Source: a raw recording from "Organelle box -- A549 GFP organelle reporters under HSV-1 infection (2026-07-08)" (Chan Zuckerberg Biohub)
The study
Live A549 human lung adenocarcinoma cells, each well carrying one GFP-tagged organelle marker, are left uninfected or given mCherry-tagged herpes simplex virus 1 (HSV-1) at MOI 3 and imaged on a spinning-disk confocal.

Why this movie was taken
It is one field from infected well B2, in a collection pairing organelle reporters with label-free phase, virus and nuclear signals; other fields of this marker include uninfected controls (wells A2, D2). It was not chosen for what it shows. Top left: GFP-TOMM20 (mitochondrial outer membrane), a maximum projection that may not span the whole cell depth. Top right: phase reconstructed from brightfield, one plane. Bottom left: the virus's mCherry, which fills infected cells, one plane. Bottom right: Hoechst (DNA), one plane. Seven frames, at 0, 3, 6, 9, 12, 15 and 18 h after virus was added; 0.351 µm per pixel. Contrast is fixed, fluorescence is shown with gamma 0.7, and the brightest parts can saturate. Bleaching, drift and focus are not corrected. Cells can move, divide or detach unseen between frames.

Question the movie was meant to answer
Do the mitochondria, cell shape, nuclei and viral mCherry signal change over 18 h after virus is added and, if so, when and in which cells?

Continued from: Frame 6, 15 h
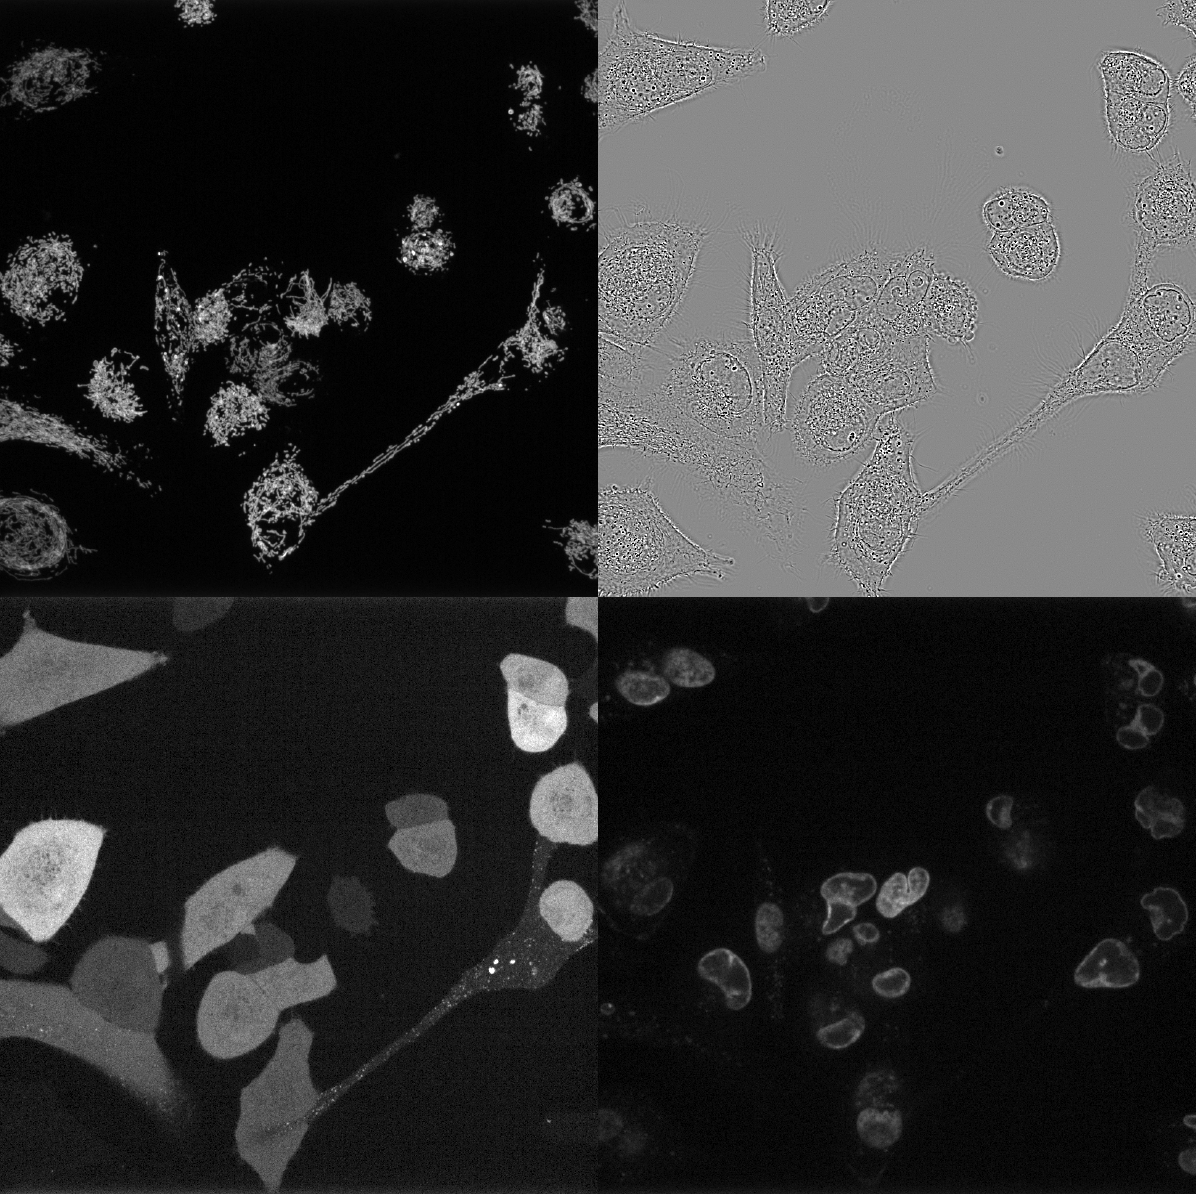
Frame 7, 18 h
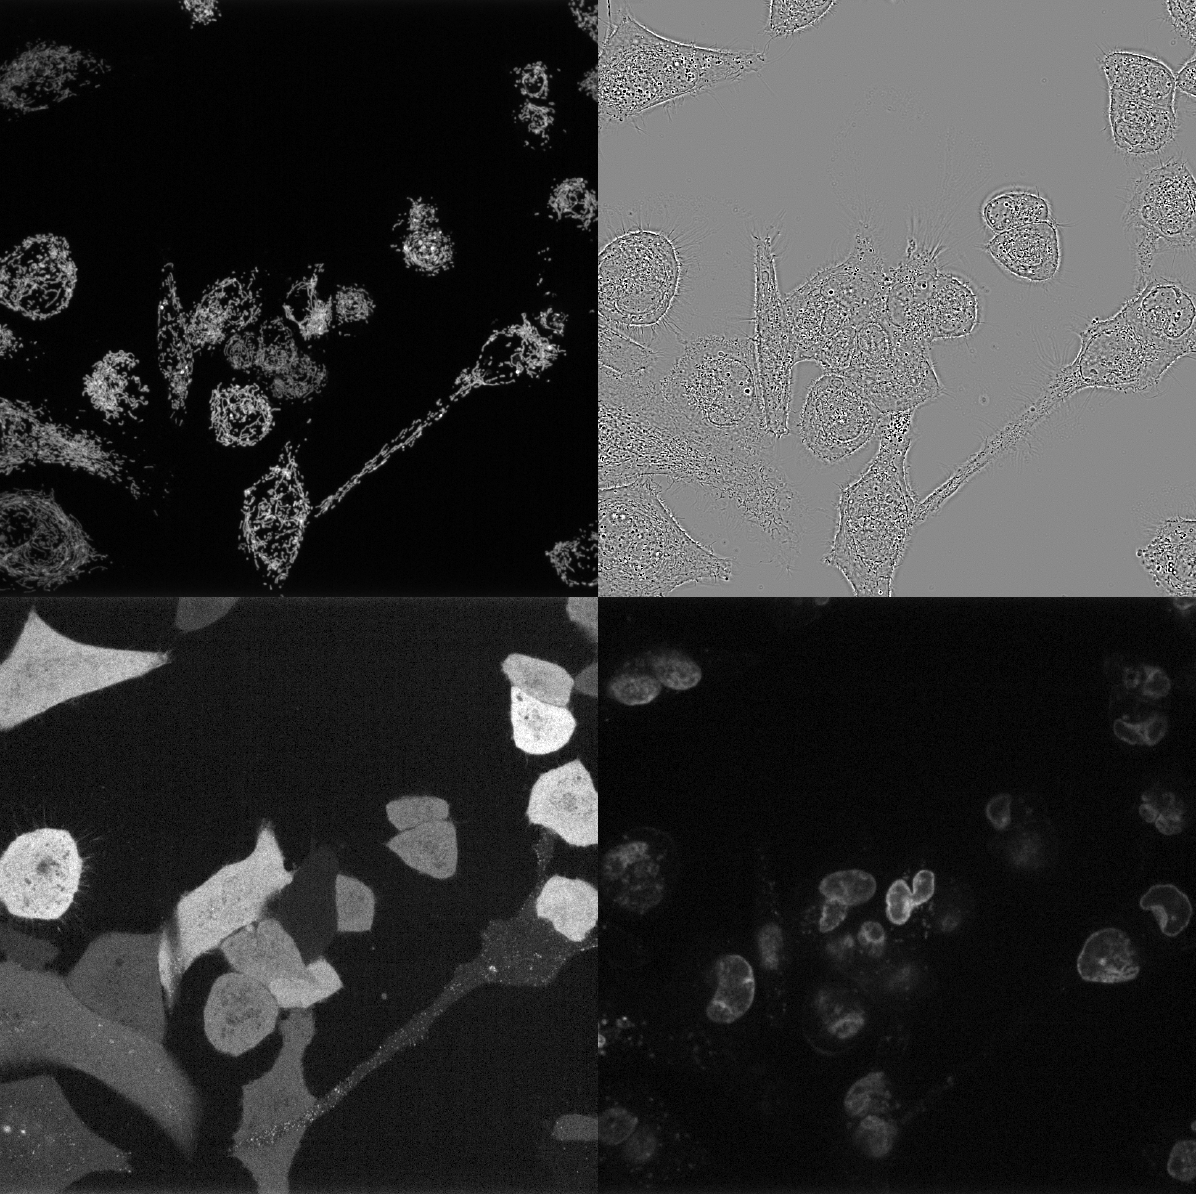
By 18 h viral gene expression has reached nearly every cell, though at different rates. The lower-left corner cell has become clearly mCherry-positive, and the island's rightmost and central cells have brightened. Reporter has levelled off or dipped in the left-hand cell, the long lower-left cell and the round island cell, and rises only slowly in the lowest cell, perhaps because expression or host synthesis is waning, though thickness and focus also count. The spindle cell remains near background, appearing as a dark strip across its bright neighbour, so it is uninfected, restricted or very delayed.

The left-hand cell has drawn in and rounded, leaving fine retraction fibres. This probably reflects weakening adhesion and cytoskeletal remodelling, typical HSV-1 cytopathic effects, but it remains attached. Dark gaps in its mCherry suggest reporter-excluding organelles or vacuoles.

TOMM20 now rings the nuclei of this cell and the round island cell. The long lower-left cell holds short, scattered rods and the spindle cell small pieces, while the corner cell keeps long curved tubules despite its new reporter. Mitochondrial form thus doesn't follow reporter level.

The upper-left cell's two nuclei still look filled despite strong mCherry, again separating reporter level from nuclear stage. The large right-hand cell's brightest puncta have faded or left the plane. No lysis is visible.

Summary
HSV-1 delivers its genome to the nucleus, where it is transcribed and replicated, and virus-driven mCherry reports that this expression is under way. These A549 cells entered that program asynchronously. None had visible reporter at 0 or 3 h; one was clear and two barely detectable at 6 h, with several at 9 h, most by 12–15 h and nearly all by 18 h. A spindle cell stayed near background. From 9 h, nuclei in many cells changed from filled, textured chromatin to Hoechst rims around dim interiors, probably because replication compartments displaced host chromatin.

The cells also pulled in, from 6 h and often before visible reporter: cover fell from 58% of the field at 3 h to 44% at 12 h, then held. Some cells blebbed at 6–12 h and recovered, and a few respread. TOMM20-labelled mitochondria became short and dense around nuclei in several strong expressers and broke into rods or pieces in the long lower-left cell and the spindle cell, but stayed filamentous in others. No lysis was visible, so these cells were remodelled and mostly still attached.

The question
Viral mCherry changes clearly: first in the upper right-hand chain at 6 h, widespread at 9 h, present over about four-fifths of the cell-covered area by 18 h, and absent from three uninfected fields. Nuclei change clearly too, at 9 h in the lowest cell and right-hand chain and by 15 h in several island cells; rimmed nuclei are rare in uninfected fields, although focus hides some here. Cell shape changes as well: cover also fell in two other infected fields, while three uninfected fields spread toward confluence. That ties retraction to the infected wells, but not cell by cell to reporter. Mitochondria are the least certain. Lengthening at 3 h also occurs in uninfected fields, and later shortening affects only some cells, including the mCherry-negative spindle cell. There is no field-wide fragmentation. In infected fibroblasts, mitochondria elongate and gather near the nucleus at 8–12 h (PMC11045090); only the gathering resembles what many cells do here.

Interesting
1. Nuclear remodelling and reporter level separate. The large right-hand cell from 15 h, and an island cell with paired nuclei by 18 h, have rimmed chromatin but weak mCherry, while the upper-left cell is bright with two filled nuclei. Reporter output may depend on promoter timing, host shutoff or cell volume. Moderately sure, as Hoechst is one plane. Test: stain ICP8 and ICP4 with z-stacks, and block replication with acyclovir.

2. Retraction and blebbing often precede visible reporter. Retraction is probably infection-linked, through early viral genes or the inoculum. Blebbing starts by 6 h and is reversible in several cells, but it also occurs in uninfected clusters and in another infected field at 0 h, so low confidence in a viral cause. Test: image every few minutes with inactivated virus and a ROCK inhibitor.

3. The spindle cell stays near background beside bright neighbours, with a filled nucleus at 15 h and mitochondria that break up from 12 h. It could be uninfected, restricting the virus, or responding to neighbours' signals. The low reporter is fairly certain, the cause unknown. Test: viral-genome FISH, an interferon reporter and JAK inhibition.

